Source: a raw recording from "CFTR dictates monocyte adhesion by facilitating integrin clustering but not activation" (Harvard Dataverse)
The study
The authors ask how CFTR, the protein mutated in cystic fibrosis, bears on monocyte adhesion and integrins. Flow-chamber recordings were made on three days, with or without the chemokine CCL2 and with 0, 10 or 50 µM CFTR inhibitor.

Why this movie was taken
It is one of several fields of the condition without CCL2 (inferred from the folder label) and with 50 µM inhibitor (compound and timing not recorded). 'Rolling' is the assay name, not a description of each cell. The monocytes' source is not recorded for this assay; the paper describes a chamber coated with P-selectin and ICAM-1. Greyscale is transmitted light with DIC-like relief; nothing is fluorescent, so integrins cannot be seen. Flow runs right to left (inferred from motion); shear stress is unknown. Dark bands at top or bottom appear to be channel walls. Single panel, 512 x 512 px, about 0.97 µm per pixel (inferred). 200 frames, 0.3 s apart, 0 to 59.7 s: every third raw frame, fixed contrast, no registration or shading correction. Time since flow began is unknown, and cell density differs between fields.

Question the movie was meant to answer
How do monocytes treated with CFTR inhibitor, without CCL2, behave on the coated surface under flow?

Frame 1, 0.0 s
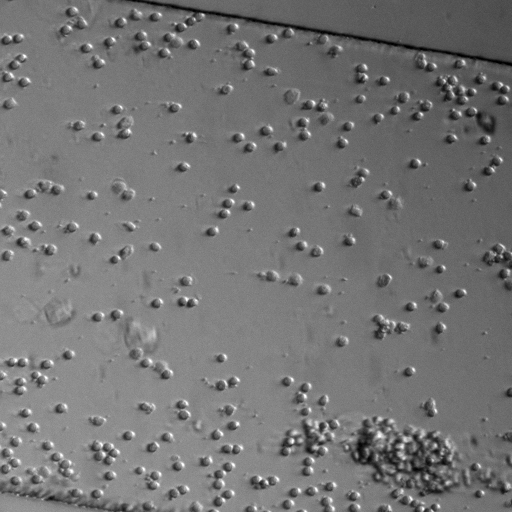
Monocytes in this chamber meet a floor coated with P-selectin and ICAM-1, a stand-in for inflamed vessel wall. In blood vessels, PSGL-1 on the monocyte forms fast, short-lived bonds with P-selectin; flow pulls on them, and new bonds at the front replace those breaking at the rear, so the cell rolls. Arrest needs the β2 integrins LFA-1 and Mac-1 to bind ICAM-1. These rest mostly in a low-affinity state until signals activate them from inside the cell. A chemokine such as CCL2, acting through CCR2, is the usual one, but P-selectin binding can itself extend β2 integrins locally, as shown in neutrophils [PMC9692129]. CCL2 is absent here, so this field asks whether cells given CFTR inhibitor roll, detach or hold without that signal.

At the start, many monocytes already lie in the plane of the floor, most of them round and about 11 µm across, with little sign of spreading. They sit singly, in pairs or in small groups, and a dense aggregate lies near one wall, where cell–cell contacts probably help to hold its cells together. A few larger, grainier cells may be flattened or damaged, and the small particles beside some cells could be platelets or fragments. Round shape fits rolling or early arrest equally well, so only displacement over the next frames can tell which bonds dominate.

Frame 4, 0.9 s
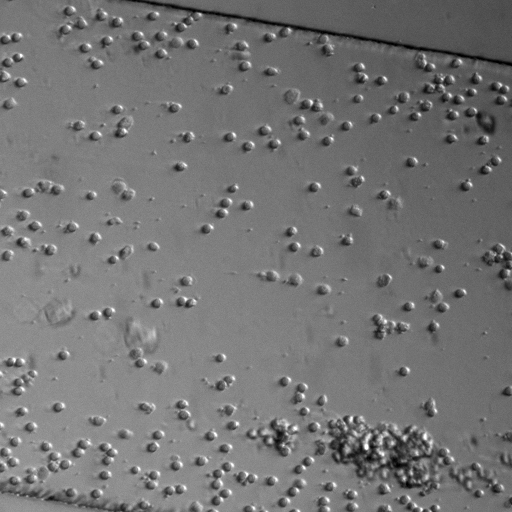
Most round monocytes are rolling slowly rather than arrested. Over 0.9 s many creep about 2–4 µm downstream, less than half a cell diameter, while a few shift by 8–15 µm. Such slow, uneven travel fits P-selectin–PSGL-1 bonds that break and re-form, with the longer shifts probably marking moments when fewer tethers held.

A second group does not move measurably, including most larger, grainier cells and some round ones with particles beside them. Firmer adhesion, perhaps through ICAM-1, could hold them, but so could damage or nonspecific sticking, and 0.9 s is too short to separate a pause from arrest.

The dense aggregate is moving as a whole: it travels about 20 µm downstream, and the smaller clump ahead goes farther, its cells changing arrangement as if tumbling. Clumps reach up into faster flow and share few floor contacts among many cells, which probably explains why they outrun single rollers.

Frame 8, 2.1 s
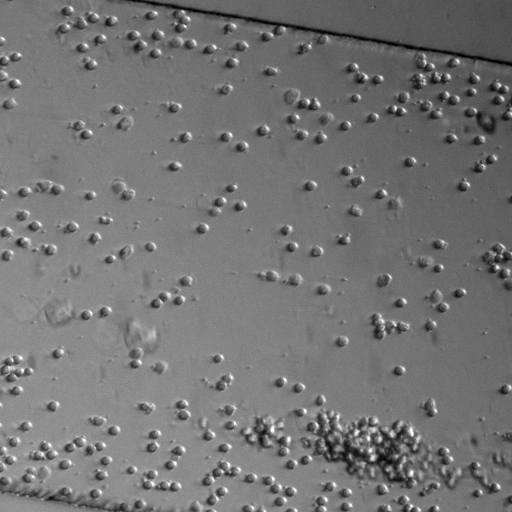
Without CCL2, rolling remains the main behaviour: over 1.2 s many round monocytes creep another 2–6 µm downstream, while some neighbours cover 10–20 µm. Most of the larger, grainier cells still do not move, so their hold now outlasts a brief pause, though this cannot tell ICAM-1 bonds from damage.

Some attachments fail outright. One of two touching monocytes just upstream of the small clump disappears between 1.5 and 1.8 s while its partner stays, and a round cell beside a grainy one also leaves. Their last tethers probably broke before new bonds formed.

The large aggregate advances more slowly than before, roughly 15 µm, as its leading lobe rounds up and its cells rearrange; the small clump keeps pace and leaves a cell behind. A five- or six-cell group farther across the floor barely moves, so grouping alone does not make cells fast, as I had suggested. The number and strength of floor contacts probably matter more.

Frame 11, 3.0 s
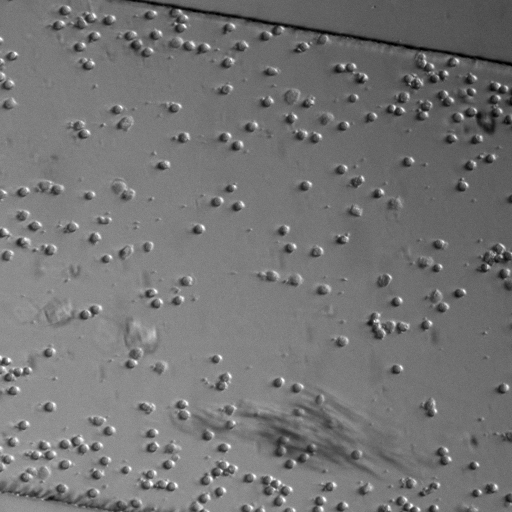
The large aggregate and the small clump lose their hold on the floor and are swept away as loads that their remaining tethers could not bear. Until 2.7 s the aggregate crept about 10 µm downstream; by 3.0 s both are gone, replaced by long streaks running roughly along the channel, made by cells moving far during a single exposure. The change is too abrupt for continued rolling. Probably drag on a tall mass overloaded a few contacts, and each rupture shifted force onto the rest. A surge in flow could have helped, but single cells nearby do not lurch with it.

Several round monocytes remain within the old footprint, so their own floor bonds outlasted any links to the mass. Elsewhere rolling continues, mostly 2–6 µm with some moves of about 10 µm, and one small cell in a trio detaches by 2.4 s. The grainy cells and the five- or six-cell group still hold, supporting contact number and strength, relative to drag, as the deciding factor.

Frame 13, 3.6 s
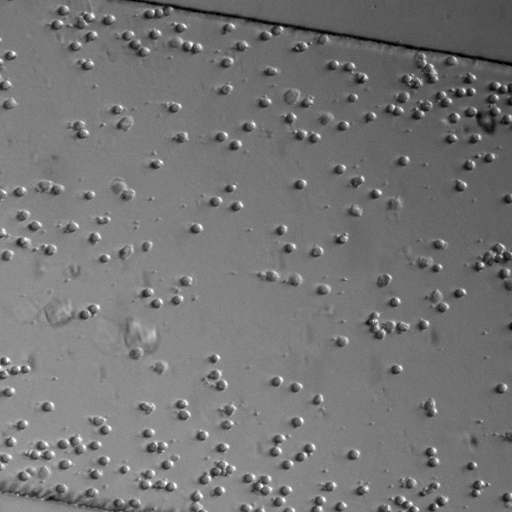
The aggregate's release does not dislodge the monocytes beneath it, which shows that their floor tethers bear load separately from their contacts with the mass. By 3.3 s the streaks are gone, and about a dozen round cells remain in and around the old footprint. One of them shifts about 9 µm across the flow as the mass clears, probably dragged or released from a neighbour, then holds steady. Many round cells still creep only 1–5 µm over 0.6 s, which weakens the idea of a lasting flow surge, though a very brief one remains possible.

Tether failure continues cell by cell. Two round monocytes downstream of the footprint vanish by 3.3 s, one leaving its touching partner behind. Others slip and recapture: a pair by the far wall hops about 15–18 µm and comes to rest behind the cell ahead, and one cell in a pair rolls about 11 µm past its partner. Most grainy cells and the five- or six-cell group stay put.

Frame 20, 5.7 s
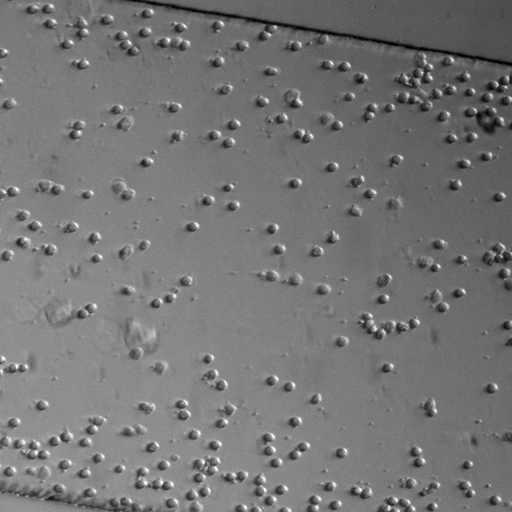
Without CCL2, contacts between monocytes now help decide who leaves. Near the near wall, one cell of a pair swings around its partner by 5.1 s and touches a third monocyte. By 5.7 s that cell and the third look smeared and are moving downstream together, while the old partner stays. The added drag of a linked pair probably broke their few floor tethers, though chance rupture is possible. A row of three beside the far wall is also down to one.

Most single cells still roll, covering about 3–10 µm in 2.1 s, and some particle-bearing cells roll too. One advances about 11 µm and comes to rest against a stationary grainy cell, so held cells can also act as obstacles. The five- or six-cell group, which I had called stationary, stretches: its leading cells creep about 7 µm, the middle holds and a roller joins behind. Several round monocytes do not move measurably, so firm holding is not limited to grainy cells, but its molecular basis is unseen.

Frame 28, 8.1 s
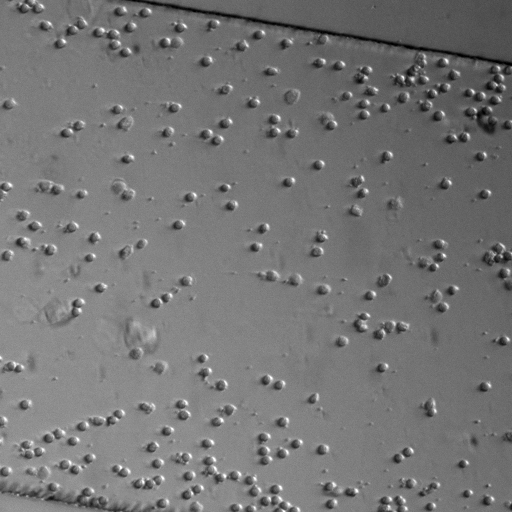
Without CCL2, monocytes that slip can regain the floor within a fraction of a second. The linked pair whose tethers I thought had failed near the near wall was recaptured by 6.0 s, so that was a slip rather than a departure. The pair barely advances until 7.2 s, then hops again and lodges against a grainy cell by 8.1 s. A particle-bearing cell similarly breaks from a neighbouring group around 6.6 s and settles about 14 µm downstream. P-selectin–PSGL-1 bonds form fast enough to catch a cell still moving close to the floor, so they probably explain these rescues, though contact with held cells also stops some.

Elsewhere, most rollers cover 5–20 µm in 2.4 s. The leading cells of the stretched group pull away from its anchored middle, indicating that their mutual links are weaker than the middle cells' floor bonds. Several round monocytes stay fixed throughout, so firm holding persists without added chemokine; its molecular cause remains unseen.

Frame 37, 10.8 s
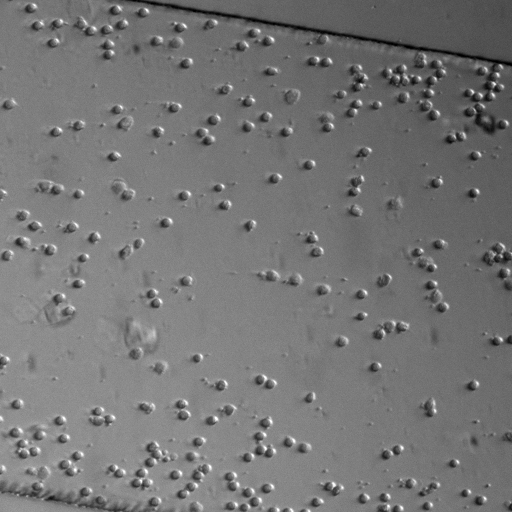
Without added CCL2, held monocytes act as pivots and obstacles for rolling ones. The upstream cell of one pair swings about 14 µm around its fixed partner, slows and then stays beside it by 9.9 s. Two others reach a large flattened body: one rolls about 18 µm around its edge, slowing as it goes, and the other edges onto it. Contact or extra adhesive surface probably adds resistance to floor tethers.

Nearer the near wall, a loose chain breaks up as one roller creeps until 9.0 s, then jumps about 16–26 µm by 9.6 s (it passes close to a neighbour, so its identity is uncertain), while a held cell stops moving neighbours from staying in line. Such stop-and-go motion fits tether rupture and recapture. Losses continue. Two of the stretched group's three leading cells go together by 8.7 s, while the third, a small cell, stays on the floor and creeps slowly and the anchored middle holds; each cell's own floor bonds therefore outweigh its contacts with neighbours. Another cell vanishes, leaving particles behind.

Several round cells near the downstream edge stay fixed while a neighbour rolls about 22 µm, so cell state or local coating, rather than flow alone, probably sets the difference.

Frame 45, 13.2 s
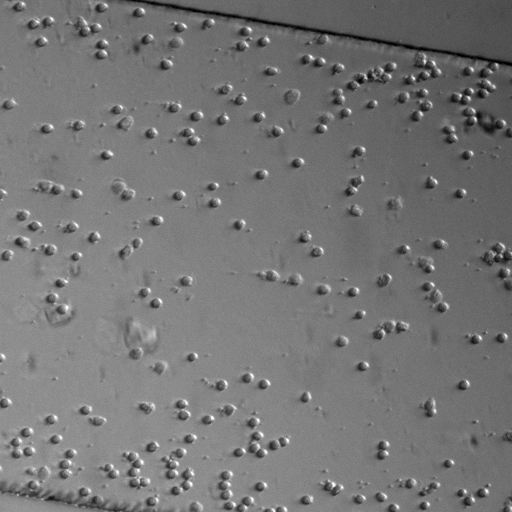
Without added CCL2, the population keeps the same rolling regime: most rollers advance about 5–15 µm in 2.4 s, while many round and grainy cells stay fixed. This persistence argues for stable differences among cells or patches of coating rather than brief pauses.

Contacts between monocytes remain weak and temporary. In a trio near the near wall, the middle cell holds while one neighbour rolls about 12 µm away and the other detaches between 12.3 and 12.9 s. Another pair opens a gap because its leader rolls faster, and elsewhere a rear cell swings about 14 µm to lie beside its slowly creeping partner. Each cell's own floor bonds probably set its fate.

The large flattened body slows cells without capturing them: its two visitors creep about 5–8 µm, while a nearby roller covers 17 µm.

Moving cells can dislodge others. A fast body, blurred at 10.8 s, stops among a near-wall group at 11.1 s just as the group's leading cell jerks about 10 µm ahead; both then slip on and are out of the group by 12.0 s. Collision probably broke the leader's tethers, though it sits so near the downstream edge of the view that it may have rolled out rather than detached. Close by, two touching cells blur at 11.1 s, slip about 14 µm together and are caught by 11.4 s, another rapid recapture.

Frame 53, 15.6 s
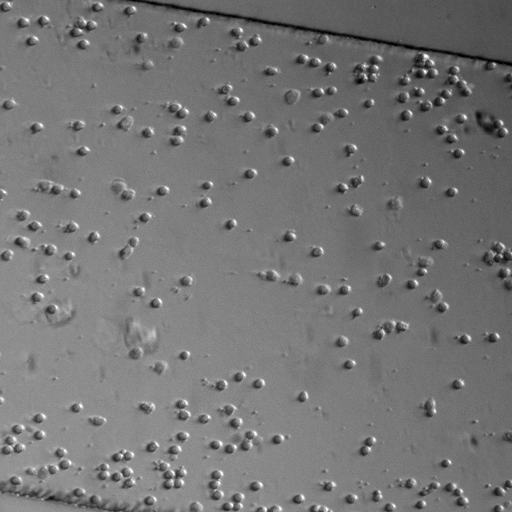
Rolling still dominates without added CCL2: most mobile monocytes cover about 4–16 µm in 2.4 s. One free roller travels about 24 µm in repeated small advances rather than a single leap, as expected when P-selectin tethers break and are quickly replaced. Many round and grainy cells have not moved.

Near the far wall, a loose row closes into a compact cluster as rear cells catch slower ones. Its leading cell disappears between 14.1 and 14.4 s, with a faint streak just downstream. Just ahead of it, one cell of a stacked pair swings around its partner into the lead, so contacts can guide motion without holding cells. Similarly, two rollers leave held grainy neighbours, while another runs into a held, particle-bearing cell.

The two visitors to the large flattened body now advance about 10 and 14 µm, close to free rollers, so the braking I inferred there was weak or temporary. Elsewhere, pairs lose members while partners remain, consistent with each cell depending mainly on its own floor bonds.

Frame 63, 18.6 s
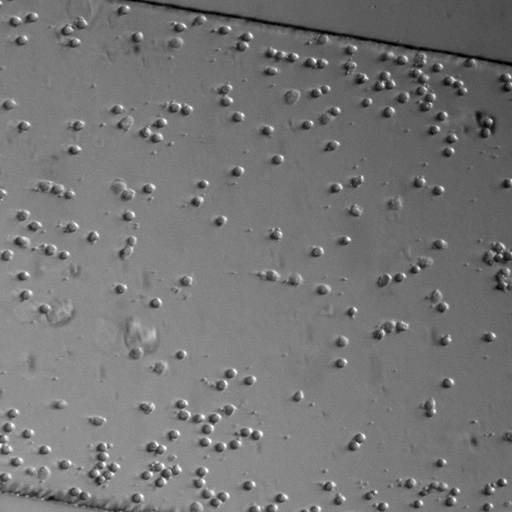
Groups of monocytes form and break up because each cell rolls at its own speed; without added CCL2, no lasting cell–cell adhesion is evident. Near the far wall, a compact cluster barely moves until 16.5 s, then opens into a chain by 17.1 s as its leading cells roll toward the row ahead, leaving a grainy member behind. A neighbouring group also loses rollers from around a held grainy cell. Meanwhile, near the opposite wall, separate rollers close into a tight cluster, probably because slower leaders let followers catch up.

Most mobile cells cover about 4–19 µm in 3 s, but one rolls steadily for about 33 µm past held neighbours. That spread under the same flow fits differences in PSGL-1 tethering or local coating.

Contact with a held cell does not guarantee rescue: in midchannel, one roller closes on a stationary grainy monocyte by 18.0 s, then is gone by 18.6 s, while the grainy cell stays. Many other round cells also remain fixed.

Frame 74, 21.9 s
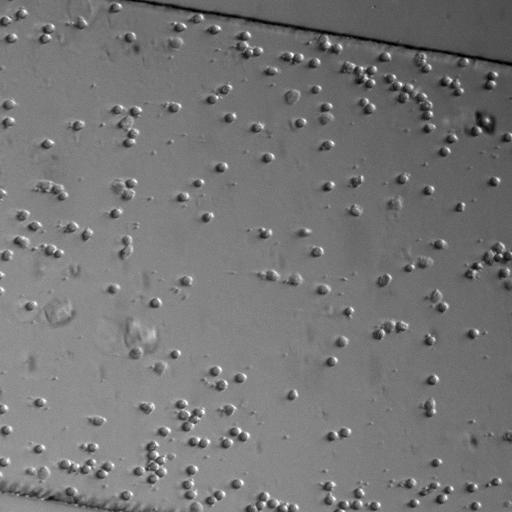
Without added CCL2, single monocytes pass between slow rolling, fast slipping and release within seconds, so these are changing bond states rather than fixed cell types. In midchannel, one roller covers about 40 µm, speeding up from roughly 5 to 13 µm per 0.6 s and looking smeared at the end, as if its tethers were failing faster than they formed. A small cell entering from upstream does the reverse: it jumps about 35 µm, then slows to about 10 µm by 21.9 s, probably as new P-selectin bonds brake it.

Another roller swings against a held grainy cell by 19.8 s, looks blurred at 20.4 s and is gone at 20.7 s, another failed rescue. A small clump also slips off the upstream-edge aggregate after 21.3 s.

The tight cluster near the near wall opens into a row behind a held cell, confirming weak mutual links. Most other rollers cover 6–26 µm, while grainy and several round cells remain fixed.

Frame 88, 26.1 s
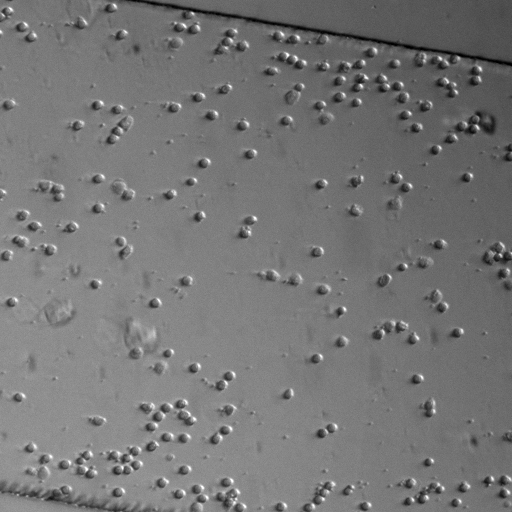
Slipping monocytes can recover without added CCL2. The smeared midchannel roller, which I read as losing its tethers, brakes instead: it slows from about 12 to 5 µm per 0.6 s by 24.6 s, becomes sharp and draws level with a slower particle-bearing cell by 26.1 s. New P-selectin bonds probably formed faster than old ones broke.

Other cells do not recover. A small, fast roller reaches a held grainy cell at 24.0 s, almost stops beside it, then is gone by 25.5 s. The clump from the upstream-edge aggregate creeps until 24.0 s, blurs at 24.6 s and disappears, probably another abrupt tether failure under load. Elsewhere, a round cell lingers against a grainy neighbour, then rolls about 25 µm in 1.5 s once clear, so contact can delay a roller without capturing it.

Crowded cells near the far wall spread apart, again showing weak mutual links. Most rollers cover about 4–27 µm in 4.2 s, while the grainy cells and several midchannel round cells stay fixed.

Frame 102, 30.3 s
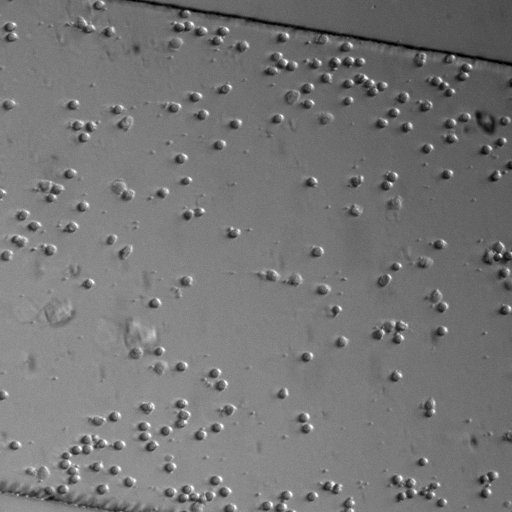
Neighbouring monocytes continue to change places because each rolls on its own tethers. In midchannel, one cell rounds its slower partner and travels about 50 µm in 4.2 s, while the partner moves only about 11 µm; it slows by 29.7 s on reaching another slow roller. Two other pairs also exchange leaders. Such differences within a pair argue against flow differences as the main cause and favour differing PSGL-1 tethering or very local coating.

Near the near wall, a compact cluster opens by 28.2 s into a chain bending downstream. Above it, a roller rests beside a held grainy cell, hops about 28 µm past it between 27.3 and 27.6 s, creeps only about 7 µm over the next 1.8 s, then is gone by 29.7 s. Another breaks from the column behind at 28.5 s and covers about 30 µm in slips and pauses before it slows beside a held particle-bearing cell. These sequences again fit rupture followed by recapture or release.

New rollers enter from upstream, while grainy and several round midchannel cells remain fixed without added CCL2.

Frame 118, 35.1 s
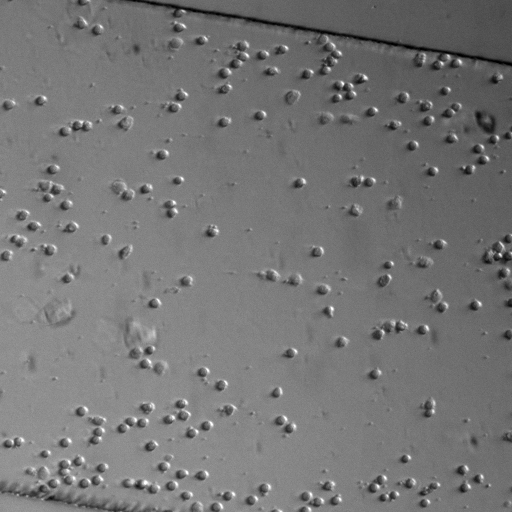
Slow rolling does not guarantee a secure hold without added CCL2. One midchannel monocyte creeps steadily for about 12 µm until 34.2 s, then is gone by 35.1 s. With so few P-selectin tethers probably carrying a roller at once, chance rupture of the last ones could release even a slow cell.

Contact again fails as a rescue: a round monocyte edges about 9 µm to lie against a held grainy cell by 32.7 s, and has left by 33.6 s. A rolling pair travels about 17 µm to a held, particle-bearing cell; the leader remains beside it, but its partner disappears after 34.2 s. The old five- or six-cell group also loses a round member while its grainy cells stay.

Other rollers negotiate obstacles, one covering about 35 µm as it passes a held grainy cell near a second large flattened body, farther upstream than the first. Most mobile cells advance about 10–30 µm in 4.8 s, while several round midchannel cells remain fixed, so the mixed rolling-and-holding regime persists.

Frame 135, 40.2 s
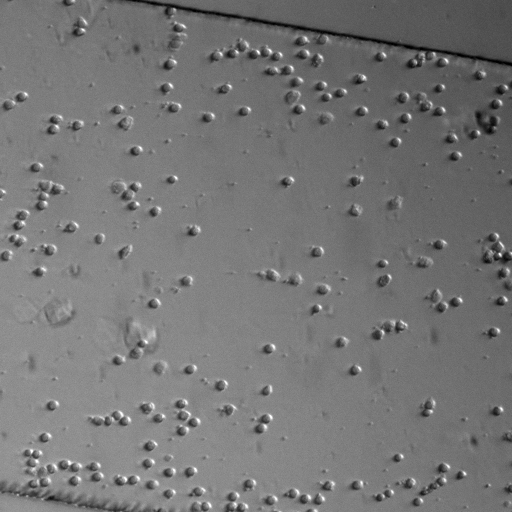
One monocyte runs through capture, slip and recapture within 5 s, again without added CCL2. A cell smeared by fast travel at 35.1 s is probably the round one creeping against a held grainy cell by 36.0 s. It stays there until 37.8 s, hops about 28 µm by 38.4 s, then brakes beside a large grainy cell and creeps only about 5 µm more. New P-selectin bonds probably caught it each time, with the held cells adding resistance.

Other contacts again fail to secure rollers. The leader left beside the particle-bearing cell is now gone, and another monocyte reaches a held midchannel row by 37.8 s, then disappears.

A touching pair separates gradually as one member rolls about 37 µm and the other 16 µm, while one cell from a far-wall column travels about 52 µm. Most other rollers cover 6–27 µm. Several round midchannel cells still hold, so the mixed regime continues.

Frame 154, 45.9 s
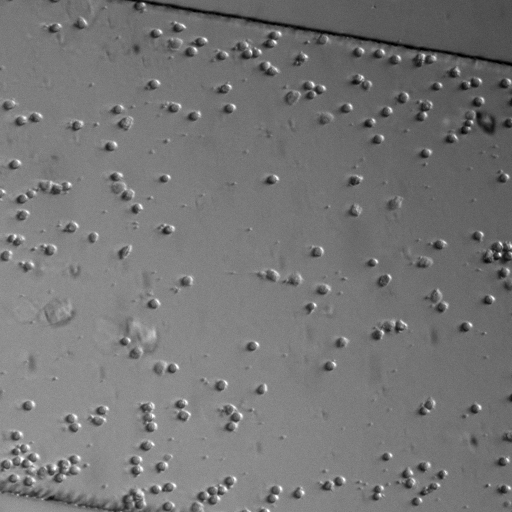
Without added CCL2, held monocytes keep shaping where rollers collect, though few are truly captured. In the near-wall half, a pair rolls about 30 µm and slows as it stacks against a held grainy cell by 44.1 s. Another roller also slows, ending in contact with a held grainy cell after about 17 µm. Nearby, a row of four rearranges: its particle-bearing member holds while two cells slip around it and travel on as a pair, and the fourth stays alongside. Along the near wall itself, rollers close into a compact clump. Obstruction and speed differences can explain this crowding; PSGL-1–L-selectin contacts between leukocytes, known from other work, could contribute but are unseen.

Release continues. Just downstream of the second flattened body, a cell rolls about 17 µm in 1.5 s, slows to a creep by 43.2 s, then is gone by 43.5 s, so braking did not secure it. Another cell is lost from a nearby group by 43.2 s. Most other rollers cover 15–30 µm, while several round midchannel cells remain fixed.

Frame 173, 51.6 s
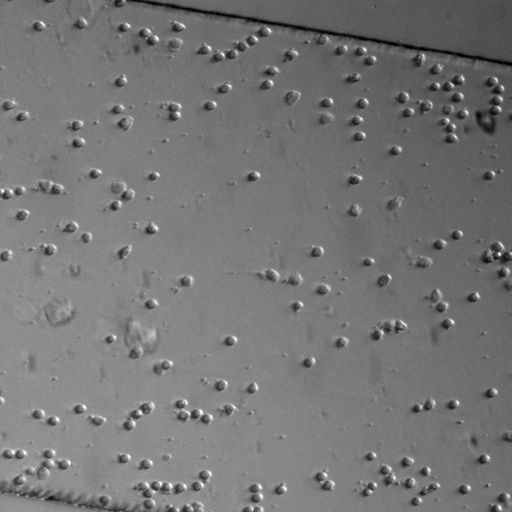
Without added CCL2, contact with held monocytes continues to delay rollers without securing them. In the far-wall half, a trio creeps only about 7 µm beside a held grainy cell until 49.2 s, then breaks up: one is gone by 49.8 s and a second by 50.7 s, and by 51.6 s the last has hopped about 21 µm downstream while the grainy cell stays. Probably each cell's last P-selectin tethers failed by chance, or one departure disturbed the others. Nearby, a small cell swings around a held, particle-bearing partner by 48.6 s and is gone by 49.8 s.

Toward the near wall, the pair that had stacked against a grainy cell slips past it, each cell travelling about 24–38 µm, and comes up behind a held pair, where it slows. The two cells that slipped around their particle-bearing neighbour roll on for about 22 and 32 µm without being caught again. The compact near-wall clump has also dispersed, supporting crowding over lasting cohesion.

New rollers arrive from upstream; most mobile cells cover 10–32 µm, one about 44 µm, while several round midchannel cells remain fixed.

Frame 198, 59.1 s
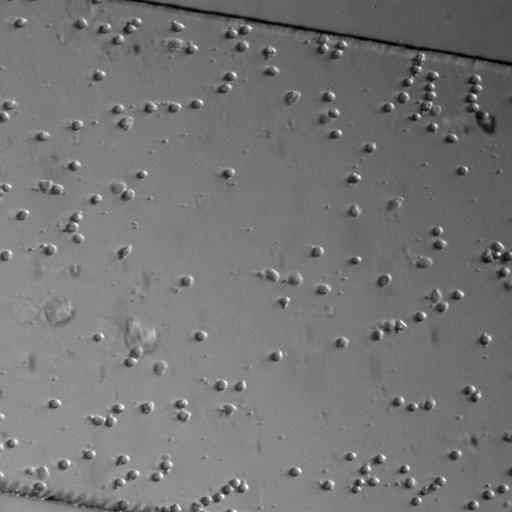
Without added CCL2, rolling remains the main behaviour to the end, and brief contact still gives little security. Near the far wall, one monocyte hops about 18 µm to a large held grainy cell by 52.8 s, leans on it until 55.2 s, is a faint blur at 55.5 s and is gone by 56.1 s. The two cells that had slowed behind a held pair creep against it until 54.9 s, slip past it together by 55.2 s and are gone by 55.8 s, while the pair stays. Their last P-selectin tethers probably broke, with one cell's slip dragging the other.

Other meetings slow cells without release: one roller is edging around a grainy cell, and another rests beside a held cell at the second flattened body after about 33 µm. Four upstream cells roll 17–24 µm in line across the flow, so neighbouring speeds sometimes match.

Most rollers cover 12–35 µm, while several round cells hold. This field therefore shows P-selectin-like rolling with some firm holding; without untreated cells or visible integrins, neither can be attributed to CFTR inhibition.

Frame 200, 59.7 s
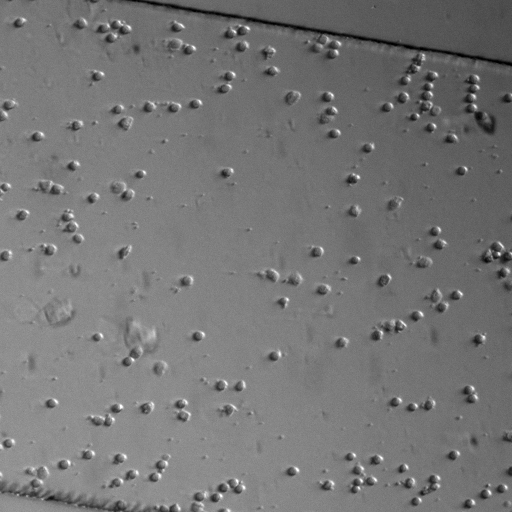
Rolling with occasional slips continues to the last frame without added CCL2. Over 0.6 s most mobile monocytes creep about 1–5 µm, a few 6–8 µm, and several round and grainy cells do not move.

Near the far wall, one member of a touching pair jumps about 12–17 µm in 0.3 s (its identity is ambiguous because the two cross), then slows to about 2 µm in the next 0.3 s, just behind another cell. Its tethers probably failed briefly before new P-selectin bonds caught it; the cell ahead was not clearly what stopped it. In midchannel, a particle-bearing cell slides about 8 µm over a held partner, slowing as it comes level, another case of contact guiding motion.

No clear detachment occurs and one cell enters from upstream, but 0.6 s is too short to call adhesion more secure. The field ends as the same mix of weakly tethered rollers and a firmly held minority, whose integrin state remains unseen.

